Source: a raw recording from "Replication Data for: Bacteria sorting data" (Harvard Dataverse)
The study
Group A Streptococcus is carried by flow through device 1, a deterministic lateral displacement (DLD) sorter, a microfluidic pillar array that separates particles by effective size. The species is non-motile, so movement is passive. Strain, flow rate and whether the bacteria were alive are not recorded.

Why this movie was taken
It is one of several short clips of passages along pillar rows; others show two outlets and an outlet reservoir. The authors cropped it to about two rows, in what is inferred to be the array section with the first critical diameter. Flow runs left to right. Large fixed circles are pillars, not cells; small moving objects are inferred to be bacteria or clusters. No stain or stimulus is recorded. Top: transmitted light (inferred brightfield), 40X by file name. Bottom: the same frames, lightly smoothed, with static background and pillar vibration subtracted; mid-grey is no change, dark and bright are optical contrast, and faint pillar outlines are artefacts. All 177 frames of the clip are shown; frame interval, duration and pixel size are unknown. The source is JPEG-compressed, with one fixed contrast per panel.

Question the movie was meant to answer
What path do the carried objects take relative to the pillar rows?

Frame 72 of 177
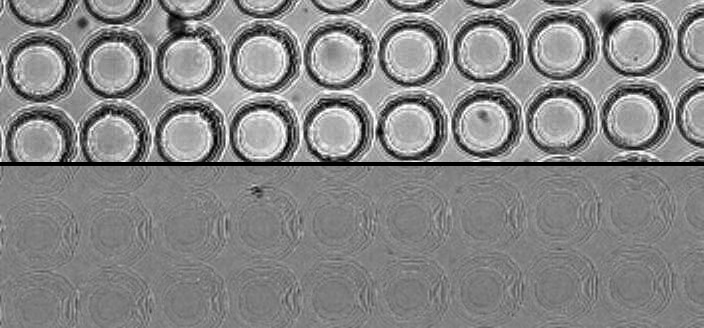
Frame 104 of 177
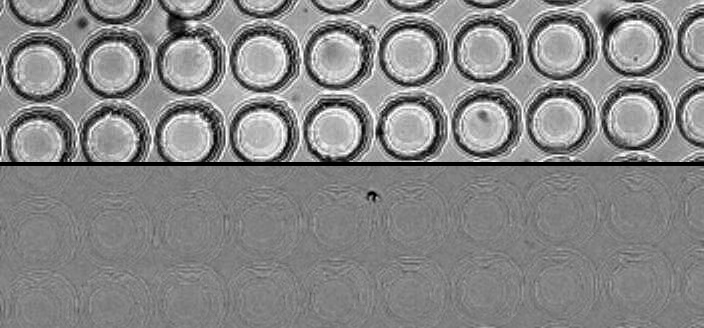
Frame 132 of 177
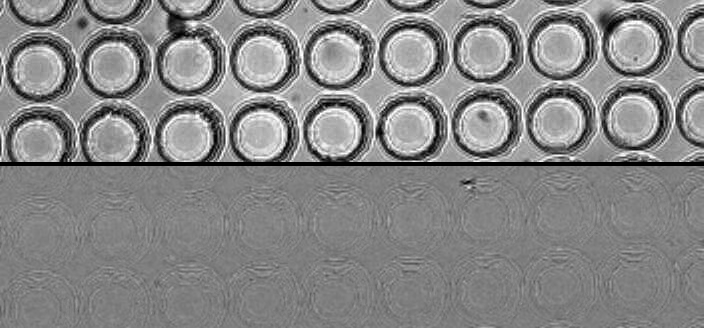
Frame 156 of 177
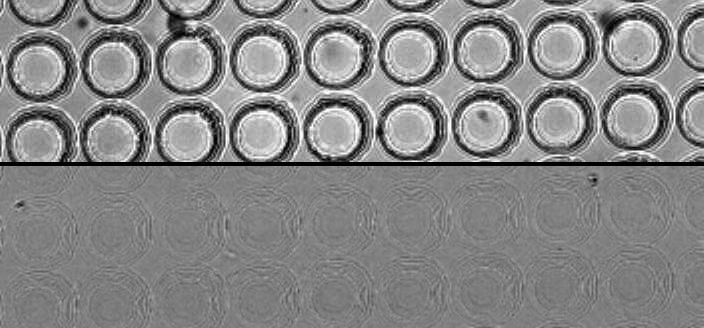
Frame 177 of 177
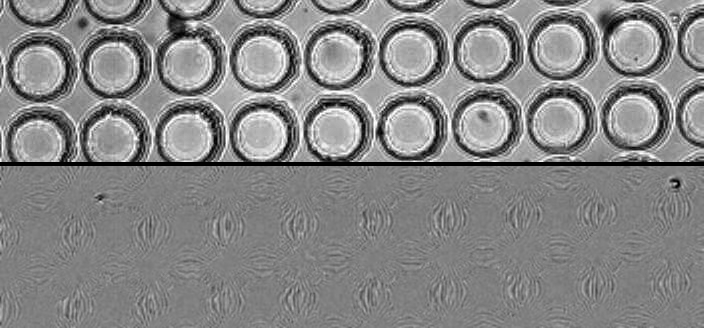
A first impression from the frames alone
The deepest dips follow the pillars that carry attached material. The movie shows dark material fixed at the upper upstream shoulders of the third and ninth pillars, and a lumpy rim on the downstream upper side of the fifth. Correcting the larger object's sampled positions for the row tilt by eye, its three deepest gap positions fall behind these same pillars (around frames 61, 104-106 and 177). It dips much less behind the seventh and eighth. The first downstream object also sits low in the gap behind the ninth pillar at frame 1, slightly deeper than the larger object at frame 177. Inference: deposits may narrow or skew the local opening and shift the object to a deeper streamline, so fouling rather than the cell's own shape could set gap depth and transit time. This is a post hoc pattern from one main object and nine gaps, so chance is a real alternative.

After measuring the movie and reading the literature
Deep dips behind dirty pillars: chance not excluded
One drifting streptococcal cluster did sink furthest behind the three pillars the first reader named, but only two of the three score as dirty and none of three other objects passing dirty pillars in two other clips sank significantly deeper there, so steering by dirt is not shown.

The tests that would establish the claim could not be run: several objects through the same dirty gaps, tracers, and before/after cleaning. The independent test that could be run, other clips with dirty pillars, did not reach significance: 0 of 3 objects, joint +1.2 px, p=0.083.

What is seen. Streptococcal clusters ride over one pillar row, sinking into each gap. In 1 object tracked through 177 of 177 frames, the deepest 3 of 9 gaps are those behind pillars 3, 5 and 9 (-23.5, -26.8, -27.7 px) and the shallowest are 7 and 8. Only gap 3 is an outlier (2.75 SD). Gap 9 is cut off and gap 0 is equally deep. Deposits score as outliers at 2 of the 3 named pillars, 3 and 9; pillar 5 scores as clean, although its upper-right rim is lumpy.

What is untested is the cause. In favour of dirt, rim score tracks depth in this movie (rho 0.80, p=0.01) and still does without gap 3 (0.71, p=0.047), and 4 of 4 objects with dirty pillars have positive differences. But those nine gaps suggested the idea, 3 and 9 against the rest gives p=0.056, and adding other clips reaches p=0.007 only by reusing the discovery data. Against dirt, the cluster crosses the blob in projection and its approach, crest and crossing time there are ordinary. Two other objects in this clip do not share its depths: one is 7 px deeper in gap 9, and a faint one is 4-5 px deeper in clean gap 7. In clip 195025 two objects crossing the same gaps share no order (rho -0.05), and the clip with no outlier pillar still varies by 3.8 px.

I lean to ordinary variation, at 0.55. The cluster's outline changes: to my unblinded eye it is compact in gaps 2, 3, 4, 5 and 9, the five deepest, and elongated in 1, 6, 7 and 8. That is a lead only: measured aspect ratio is not significant here and reverses sign in other objects. Dark signal also tracks depth (rho 0.72, p=0.03), so height or orientation could matter, and a projected movie cannot separate these. Deep dips are slow in 5 of 5 tracks, as expected between pillars.

Nearest print is PMC10043002 (opened): fouling can change a DLD device's critical diameter. A one-pillar, one-gap effect would be the new part, and it is not demonstrated. The source paper was not readable.

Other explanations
1. A deposit locally deepens the following dip (first reader): 0.3. For: gap 3; rho 0.80; pillars 3 and 9 against the rest +4.4 px, exact p=0.056; 4 of 4 objects with fouled pillars have a positive difference; pooled with the discovery movie +2.1 px, p=0.007. Against: independent clips alone p=0.07-0.083; in other2 the fouled gap ranks 5th of 9; pillar 5 is not fouled by score; no change of approach or crest path; 2 other objects in this clip do not follow the main object's depths (7 px apart at gap 9, 4-5 px apart at clean gap 7). The object crosses the blob in projection, so the blob probably does not fill the whole depth there (inference).

2. Fixed gap-to-gap differences that are not deposits (pillar shape, field position): 0.1. For: the two objects at gaps 0 and 1 agree within about 1 px; 1 of 10 cross-object correlations is significant (objects 10 and 11, rho 0.70, p=0.04; uncorrected). Against: rho -0.05 within clip 195025.

3. Height or focus in the channel, or image processing: 0.05 for the pattern as a whole. For: dark signal correlates with depth in this movie (rho 0.72, p=0.03), which could be height, orientation or motion blur. Against: two centroid definitions give the same top three.

Separate: deep dips are slow in 5 of 5 main tracks (rho 0.76-0.95), expected in slow flow between pillars; not independent support for fouling.

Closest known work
Nearest: PMC10043002 (opened at passages). It states that fouling and non-specific adsorption can change a DLD device's critical diameter over time, and shows that changing pillar diameter and gap switches bead trajectories. Differs: whole array, beads, no single deposit followed by a path measurement. Left as new, if true: a local one-gap deepening behind one dirty pillar, which is untested.

PMC13118485 (opened at passages): aggregates can change shape while moving through DLD; particle losses to clogging; cites bacterial-cluster dispersion due to shape and size. Differs: microspheres, outlet statistics.

PMC5052630 (opened at passages): orientation and deformation make red blood cells explore several streams, giving irregular paths without fouling. Differs: cell type, lane changes.

PMC6646390 (opened at passages): fouling and streamers around pillars; the one passage returned does not follow passing cells.

PMC4980593 (not opened; search result): bacterial streamers and clogging.

PMC8951003 (searched for clog, foul, adher, attach; no match): rod-shaped bacteria in DLD.

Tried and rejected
- Rim score against depth in other movies: 0.47 (other2), -0.13 and 0.47 (other3), -0.87 in other4, which has no outlier pillar.
- Pooled p=0.007: not used as proof because it contains the discovery movie.
- First pooled independent p=0.069 shuffled objects separately; p=0.083 keeps gap labels shared within a movie.
- Crest height as predictor: rho 0.15-0.53, none significant.
- Same physical pillars in several clips: texture correlations 0.24-0.33, inconclusive.
- The 0.6 fouling cutoff was chosen after seeing the scores. In other3 some high scores are dark defocused shadows that may not be attached material.
- Projection, averaging, excerpting: the movie projects the channel depth, so height and contact with a deposit are not visible. Background subtraction loses the object over the blob (x 165-185) and weakens contrast under shadows in other2/other3 (gaps 7-8), which could bias those depths. The crop and clip end cut gap 9 and hide pillar 0. None of these reorders the main object's complete gaps.
- Could not be run: several objects through gaps 3 and 5 of this movie (only one crosses), blind scoring by a second person, before/after cleaning, tracer beads.

